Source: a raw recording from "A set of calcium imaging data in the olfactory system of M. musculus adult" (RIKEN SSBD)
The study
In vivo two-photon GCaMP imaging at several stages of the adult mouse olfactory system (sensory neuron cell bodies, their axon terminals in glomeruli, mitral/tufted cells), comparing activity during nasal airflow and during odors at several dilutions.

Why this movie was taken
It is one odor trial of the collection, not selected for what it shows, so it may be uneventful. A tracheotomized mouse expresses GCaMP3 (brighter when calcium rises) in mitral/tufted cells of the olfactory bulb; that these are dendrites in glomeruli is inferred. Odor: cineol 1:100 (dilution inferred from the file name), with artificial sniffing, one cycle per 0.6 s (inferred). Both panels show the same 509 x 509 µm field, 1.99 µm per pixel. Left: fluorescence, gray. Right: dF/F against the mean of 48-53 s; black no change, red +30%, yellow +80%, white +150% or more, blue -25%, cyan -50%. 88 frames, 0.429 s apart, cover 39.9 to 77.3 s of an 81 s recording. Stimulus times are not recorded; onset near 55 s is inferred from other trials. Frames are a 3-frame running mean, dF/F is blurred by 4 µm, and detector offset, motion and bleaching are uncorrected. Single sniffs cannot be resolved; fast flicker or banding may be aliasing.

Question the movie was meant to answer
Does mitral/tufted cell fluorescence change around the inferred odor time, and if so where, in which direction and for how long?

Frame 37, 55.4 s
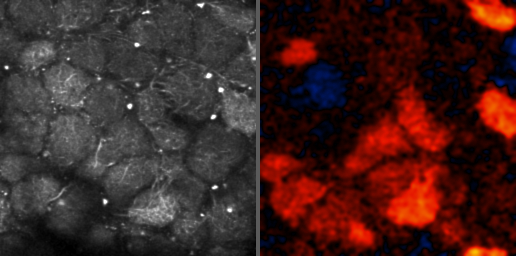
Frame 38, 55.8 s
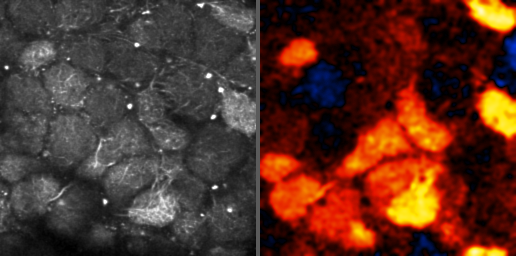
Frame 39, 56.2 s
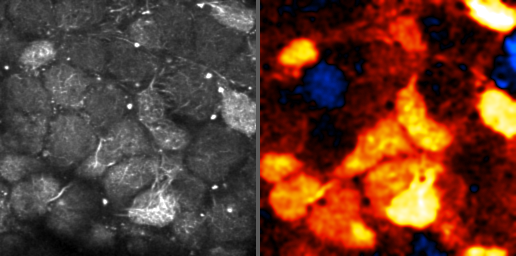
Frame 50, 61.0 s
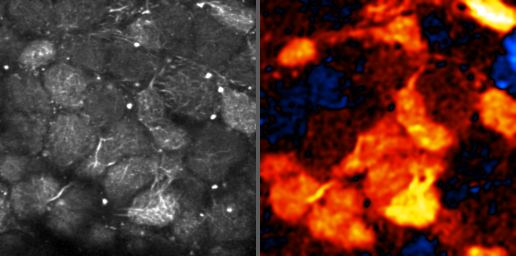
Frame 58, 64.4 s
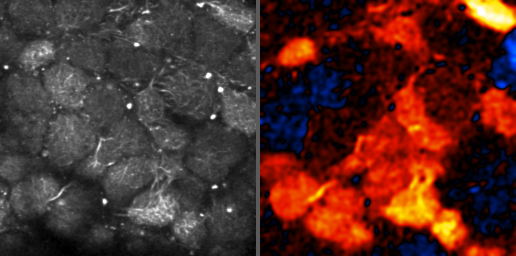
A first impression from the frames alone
Early-fading responder has the deepest, longest undershoot; an equally strong responder has almost none. Seen: right-edge tufts exceed 100% dF/F, fade to about 50% by 61 s and below 20% by 67 s, go negative at 67.8-68.3 s and stay near -25% to the end. The top-right corner starts equally strong, holds above 110% for most of the response and returns to about baseline. The bright lower tuft is intermediate: it crosses zero about 1 s later and reaches about -20% by 70.9 s. In the trial comparison in my notes, both other cineol trials repeat the right-edge versus corner difference. Inference: the quantity that makes a channel fade during odor may also produce its undershoot, for example adaptation of sensory neurons that also carry airflow-driven activity, or slow presynaptic inhibition. Response size alone does not predict it.

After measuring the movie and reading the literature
After-odor dimming poorly predicted by fading
After a cineole odor ends, the same 3 of 14 excited glomeruli (smell-processing units) in one mouse olfactory bulb stay about 15-26% dimmer than before until the movie stops, in 3 of 3 trials, and neither how strongly a unit responded nor how much it faded during the odor reliably predicts this dip.

Untested first: no airflow-off trial, reference channel, sensory-terminal image or other dose was available, so the cause of the dip is inference, and everything below concerns one field, probably one mouse.

Each glomerulus pools input from one receptor type, and the mitral and tufted tufts seen here carry its output. The observation is sound. The right-edge glomerulus peaks at +110%, is at +55% by 61 s, crosses zero at 67.8 s and averages -26% over 71-77 s. The top-right corner peaks at +146%, stays above +110% for about 8 s and ends at 0%. The bright lower tuft is intermediate at -16%. The same 3 of 14 responders dip by more than 10% in 3 of 3 trials, and none of the other 11 does. The dip fills the right-edge glomerulus with little change around it, and measured sideways drift cannot make it. Resting brightness recovers between trials, excluding cumulative bleaching. A local focus change is not excluded: right-edge texture matches baseline less well after odor than the lower tuft's does.

The proposed link to fading is not supported. Across fourteen responders rho is -0.27, p=0.36, and no alternative fade measure reaches significance. One lower-left glomerulus fades 64-71% and dips 2-5%; the upper-left and lower tufts fade 36-46% and dip 14-21%. The comparison of a few extreme cases gave the impression. Two cautions: fourteen glomeruli cannot exclude a moderate link, and in 72 non-independent responder tiles fade and dip do correlate (-0.41). The earlier zero crossing needs no special mechanism, because the right edge simply starts its fall lower.

Resting brightness is the better correlate (rho -0.77), with no such relation in baseline shams. But I narrow it: the three dippers are 3 of the 4 brightest responders, and without them rho drops to -0.56, p=0.08; subtracting surroundings leaves almost no dip in the rest. The fourth brightest dips only 5%. Three of nine non-responding or suppressed areas also end 9-11% low. A brightly resting glomerulus may carry more ongoing activity, which is lost after odor, or it may merely express more indicator.

Published work reports glomerulus-specific basal activity, partly airflow-driven though reduced by anesthesia, and suppression that often accompanies reduced glutamate input. The nearest opened paper, PMC8474650, already reports varied adaptation and suppression among mitral/tufted glomeruli. What remains is a small within-field comparison; the probable source papers could not be opened. Deciding experiments: stop airflow after odor, add a reference channel, and image terminals and tufts together.

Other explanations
A. Fade and undershoot share one cause (sensory adaptation, slow presynaptic inhibition). For: right edge fades and dips most in 3 of 3 trials; responder tiles rho -0.41; partial r with F0 held -0.42, p=0.13. Against: LL1, BR and E1 fade 47-71% and dip 5% or less; ROI correlations nonsignificant. As a general rule about 15%; for the right edge alone, open.
B. Brightness-dependent measurement effect (offset, neuropil dilution). For: offset not subtracted; relation varies with assumed offset. Against: dim BR responds +84 to +92% yet dips 2-4% by dF/F. About 15% as the cause of the brightness link; it cannot create a -26% dip in one glomerulus.
C. Focus or tissue-volume change after the response. For: drift 0.2-1.3 px, lower right-edge texture correlation, field median -2 to -3%. Against: sharp border, surroundings only -3 to -5%, corner unaffected, same map in 3 of 3 trials, F0 recovers. About 15%; no reference channel, so not excluded.
D. Postsynaptic or lateral inhibition outlasting the odor. For: 3 of 9 non-responders also low. Only tufts were imaged; cannot be separated from lost sensory drive. About 25%.
E. Bleaching: rejected as cumulative, since F0 recovers between trials.

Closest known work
NEAREST OPENED: PMC8474650 (passages): two-photon mitral/tufted glomeruli; 438/500 measurements respond then return to baseline, 62/500 are complex, including 9 suppressed and 2 with off-increase then suppression; output adapts more than input. Same: glomerulus-specific adaptation and suppression. Differs: the passages read do not relate a dip after excitation to fade, size or brightness. What is left as new is only that within-field comparison in one mouse.
PMC8059884 (passages): glutamate input adapts, facilitates or is suppressed by glomerulus; overt MT suppression often accompanies glutamate below baseline, possibly OSN adaptation. Differs: 2-4 s odors, no such comparison in passages read.
PMC4219419 (passages): 15 s odors; tufted cells phasic then weak tonic, mitral cells diverse. Differs: cell bodies.
PMC13116878 (passages): stable glomerulus-specific basal activity, partly airflow-driven, suppressed by anesthesia. Supports unequal resting calcium; the anesthesia result weakens our account if this mouse was anesthetized.
PMC4585128, PMC3578271, PMC5719977, PMC11908152, PMC3610170: opened by keyword, no such comparison found.
PMC7335155, PMC6597857, PMC8270923: search listing only.

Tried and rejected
- Fade predicts undershoot: not supported over 14 responders in 3 of 3 trials, four fade windows and percentage-point fade; contrary tile result rho -0.41 reported.
- Response size, late response, ROI position, area: no significant relation.
- Baseline variability as an index of tonic activity: -0.44, p=0.11 in responders; -0.47, p=0.02 with non-responders; weak.
- Resting brightness as a continuous rule: weakened when the 3 dippers are left out and when surroundings are subtracted, so narrowed. Cross-trial F0 and baseline shams argue against regression to the mean.
- Later offset in the lower tuft: half-fall times nearly equal.
- In-plane motion, cumulative bleaching, duplicated trials: rejected.
- Could processing produce it? A 3-frame running mean (1.3 s) and 4 um blur cannot make a dip lasting over 9 s in one glomerulus. Rescaling and offset can alter dF/F depth and the brightness link. The excerpt ends at 77.3 s of 81 s, so recovery time is unseen. dF/F uses 48-53 s, but the 40-53 s baseline is flat for these ROIs. The single plane leaves a local focus change possible. Colormap ends at +150%, near the corner's peak, so the corner may be clipped.
- A check returned no output; its tests were rerun in a check.

